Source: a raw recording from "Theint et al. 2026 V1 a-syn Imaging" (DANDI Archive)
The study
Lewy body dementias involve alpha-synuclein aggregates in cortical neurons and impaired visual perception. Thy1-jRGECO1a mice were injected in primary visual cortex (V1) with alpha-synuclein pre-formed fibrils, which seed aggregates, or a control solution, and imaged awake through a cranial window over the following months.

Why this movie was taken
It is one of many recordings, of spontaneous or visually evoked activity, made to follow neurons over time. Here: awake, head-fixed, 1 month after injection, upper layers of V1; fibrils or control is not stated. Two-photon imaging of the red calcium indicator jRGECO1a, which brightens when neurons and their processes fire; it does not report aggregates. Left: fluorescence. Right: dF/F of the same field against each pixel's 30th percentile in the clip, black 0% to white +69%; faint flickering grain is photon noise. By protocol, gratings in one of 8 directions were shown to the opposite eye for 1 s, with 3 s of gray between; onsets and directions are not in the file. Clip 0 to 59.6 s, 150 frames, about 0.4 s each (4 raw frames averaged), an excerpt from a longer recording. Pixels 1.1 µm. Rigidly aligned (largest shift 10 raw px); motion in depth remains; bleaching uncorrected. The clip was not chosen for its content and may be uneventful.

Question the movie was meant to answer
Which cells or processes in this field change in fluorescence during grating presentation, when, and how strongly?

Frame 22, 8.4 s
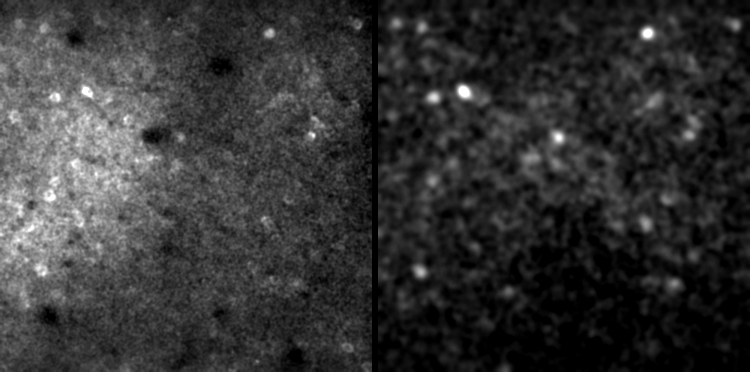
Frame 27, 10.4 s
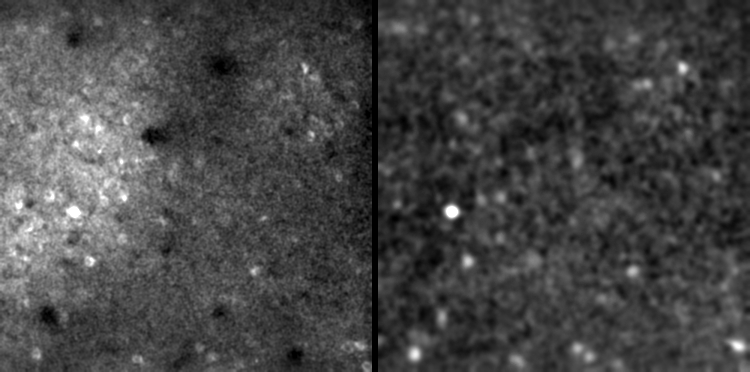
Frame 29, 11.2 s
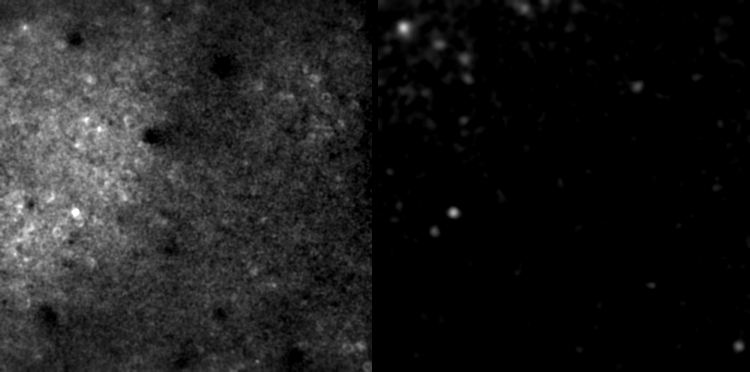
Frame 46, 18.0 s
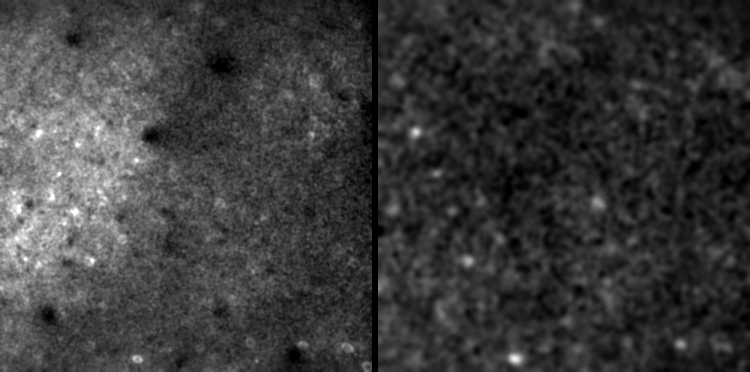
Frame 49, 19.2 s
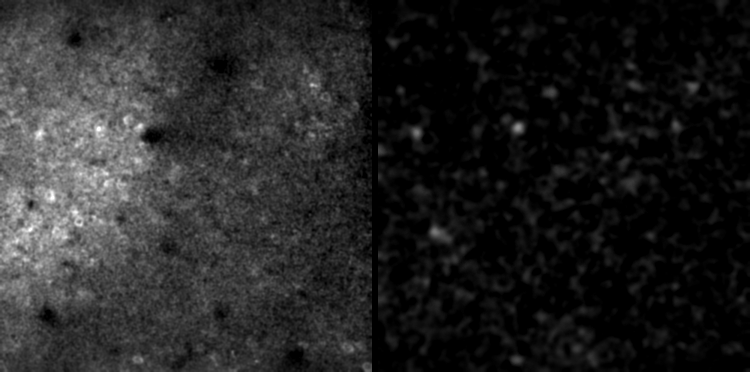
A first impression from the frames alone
The same scattered four-cell set is active together twice, about 49 s apart and off the neuropil peaks. Seen in the frames: at 8.4 s (frame 22) and 57.6 s (frame 145) the dF/F spots of these four somata lie at matching positions, and the dominant grating-cycle neuron is silent both times. The upper dimmer-region cell is hardly seen in the other sheet frames except faintly at 56.0 s. The upper brighter-region cell also fires alone at 22.0 s, so the cells can be active separately. 8.4 s falls midway between neuropil peaks and 57.6 s about 0.8 s before one. Inference: a recurring spontaneous ensemble, or a group driven by the gray interval or by arousal. Known from other work: V1 can show recurring coactive groups without a stimulus. The notes treat these events separately and do not link them.

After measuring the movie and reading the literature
Four scattered visual-cortex cells flash together twice
Four scattered nerve cells in a mouse's visual cortex lit up together on two occasions 49 seconds apart, and also rose and fell together more than independent cells would in between, but what makes them do so was not tested.

First the missing tests: the file has no stimulus times, running or pupil record, only 600 of 1500 raw frames were available, and the black-screen field of this mouse did not register. The cause of the coactivity is therefore untested. The recurrence test that the first reader asked for gives p = 0.075 for four cells over 200 shifts, which is suggestive only. An earlier version of mine that gave p = 0.43 had an edge fault and is withdrawn.

What is seen: four somata scattered over one V1 field brighten together in two episodes 49.2 s apart, 4 of 4 cells each time, at matching positions, with 0.44-0.85 and 0.31-0.76 or less neuropil-subtracted dF/F. All four exceed z 3 at no other time in 150 frames, though three of them do at the clip start and near frame 134. The grating-cycle neuron is silent both times.

Is it more than chance? The three strongest cells recur beyond shifted traces (p = 0.01). With both episodes removed, the four still co-vary: mean r 0.33, 0 of 5000 shifts, top 0.2% of random quads. They are also the tightest quad of 183 somata. Against this, two of six held-out pairs are near 0.1-0.2, a five-cell version is not above chance, and a coarse count of shared active cells does not single out these times. Tight quads occur in 5 of 5 other movies. So a co-modulated group is supported in this one clip; a recurring ensemble in the strict sense is not established.

Timing argues against grating direction: 123 frames is not a multiple of the 10-frame cycle or of the apparent 80-frame sequence, and none of the four repeats at 80 frames. The two events sit at different cycle phases, about 0.6 and 0.9, so a gray-interval response is unlikely. Field-wide arousal is not favoured, since the four do not follow the other somata, but selective arousal drive remains.

Could processing have made it? Averaging four raw frames merges firing within 0.4 s, so 'together' means within one or two such frames. The excerpt limits the count to two. The percentile baseline cannot create soma-sized spots. Lateral residual shift is 0.3 px or less, but frame 22 is among the worst in focus match (1st percentile), so a small axial shift there is not excluded.

In the 6-month field, three of the positions are nearly silent, a weak negative. The nearest paper opened, PMC8376248, reports V1 ensembles with and without gratings; PMC11015011 adds inter-stimulus ensembles. What is left as new is only this instance. The source paper was unreadable; no disease meaning can be attached.

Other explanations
1. Arousal, running or movement as the common drive: a sub-case of the best explanation, about 20%; no running or pupil record in the file, so untested. Against a field-wide form: the four do not follow global fluorescence or the mean of other somata (r -0.04 to 0.18).
2. Chance coincidence of active cells: about 17%. For: four-cell recurrence p = 0.075, five-cell p = 0.79. Against: three-cell p = 0.01 and the held-out correlation.
3. Grating-direction tuning: about 6%. Against: the interval of 123 frames is not a multiple of 10 or 80; lag-80 autocorrelation of the four is -0.27 to 0.01, while 12 other somata exceed 0.5. For remaining: order and onsets are not in the file; the fixed 80-frame sequence is inferred and ranks only 6th of 110 lags in this movie.
4. Gray-interval or offset response: about 4%. The phases differ (about 0.6 and 0.9) and most of the 15 cycles have no event.
5. Artefact: about 3%. Residual shift at the event frames is 0.3 px or less and off-cell residual images correlate only 0.14. Against my dismissal: frame 22 is at the 1st percentile of the focus proxy (frame 145 at the 18th), so a small axial shift at the first event is not excluded; the four traces correlate only -0.12 to -0.20 with that proxy, and neuropil was subtracted.

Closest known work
Nearest: PMC8376248 (opened; Long-term stability of cortical ensembles): same - awake mouse V1 layer 2/3, coactive groups during a static screen and during gratings, tested against circularly shifted activity; differs - GCaMP mice not described as disease models, 5 min sessions, followed up to 46 days. Left as new: only this instance in another indicator line and study, with fibril status unknown.
PMC11015011 (opened): V1 ensembles in awake mice with gratings, including an inter-stimulus ensemble; differs - known stimulus times and many repeats.
PMC8643497 (opened): fibril seeding, S1, raised whisking-associated correlations; differs - area, seeding site and no small recurring sets in the passages read.
PMC9534770 (not opened; search result): ongoing against evoked assemblies in auditory cortex.

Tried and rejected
My first recurrence null wrapped first and last frames together; its p = 0.43, its 'expected by chance' reading and the (1,150) top pairs are withdrawn and replaced by a check. The planted two-event ensemble was detected with the wrapped version (11.2 against null 95% 7.4); the corrected null is lower, so it would still be detected (inference).
Corrected shared-active count at z > 4: 6 for the event pair, 8 at best in the clip, null usually 5-6, so this coarser count does not single out the pair.
Whole-population pattern match: 22/145 reaches 0.29, best pairs elsewhere 0.4-0.52; not outstanding.
2-month black-screen field did not register to main (0.205 against background 0.168), so recurrence without stimuli is untested. The 6-month field registers (0.43), but one cell falls outside and the others reach only 0.15-0.22 dF/F with uncertain identity.
Not possible: running, pupil and stimulus-log tests, full-recording recurrence.

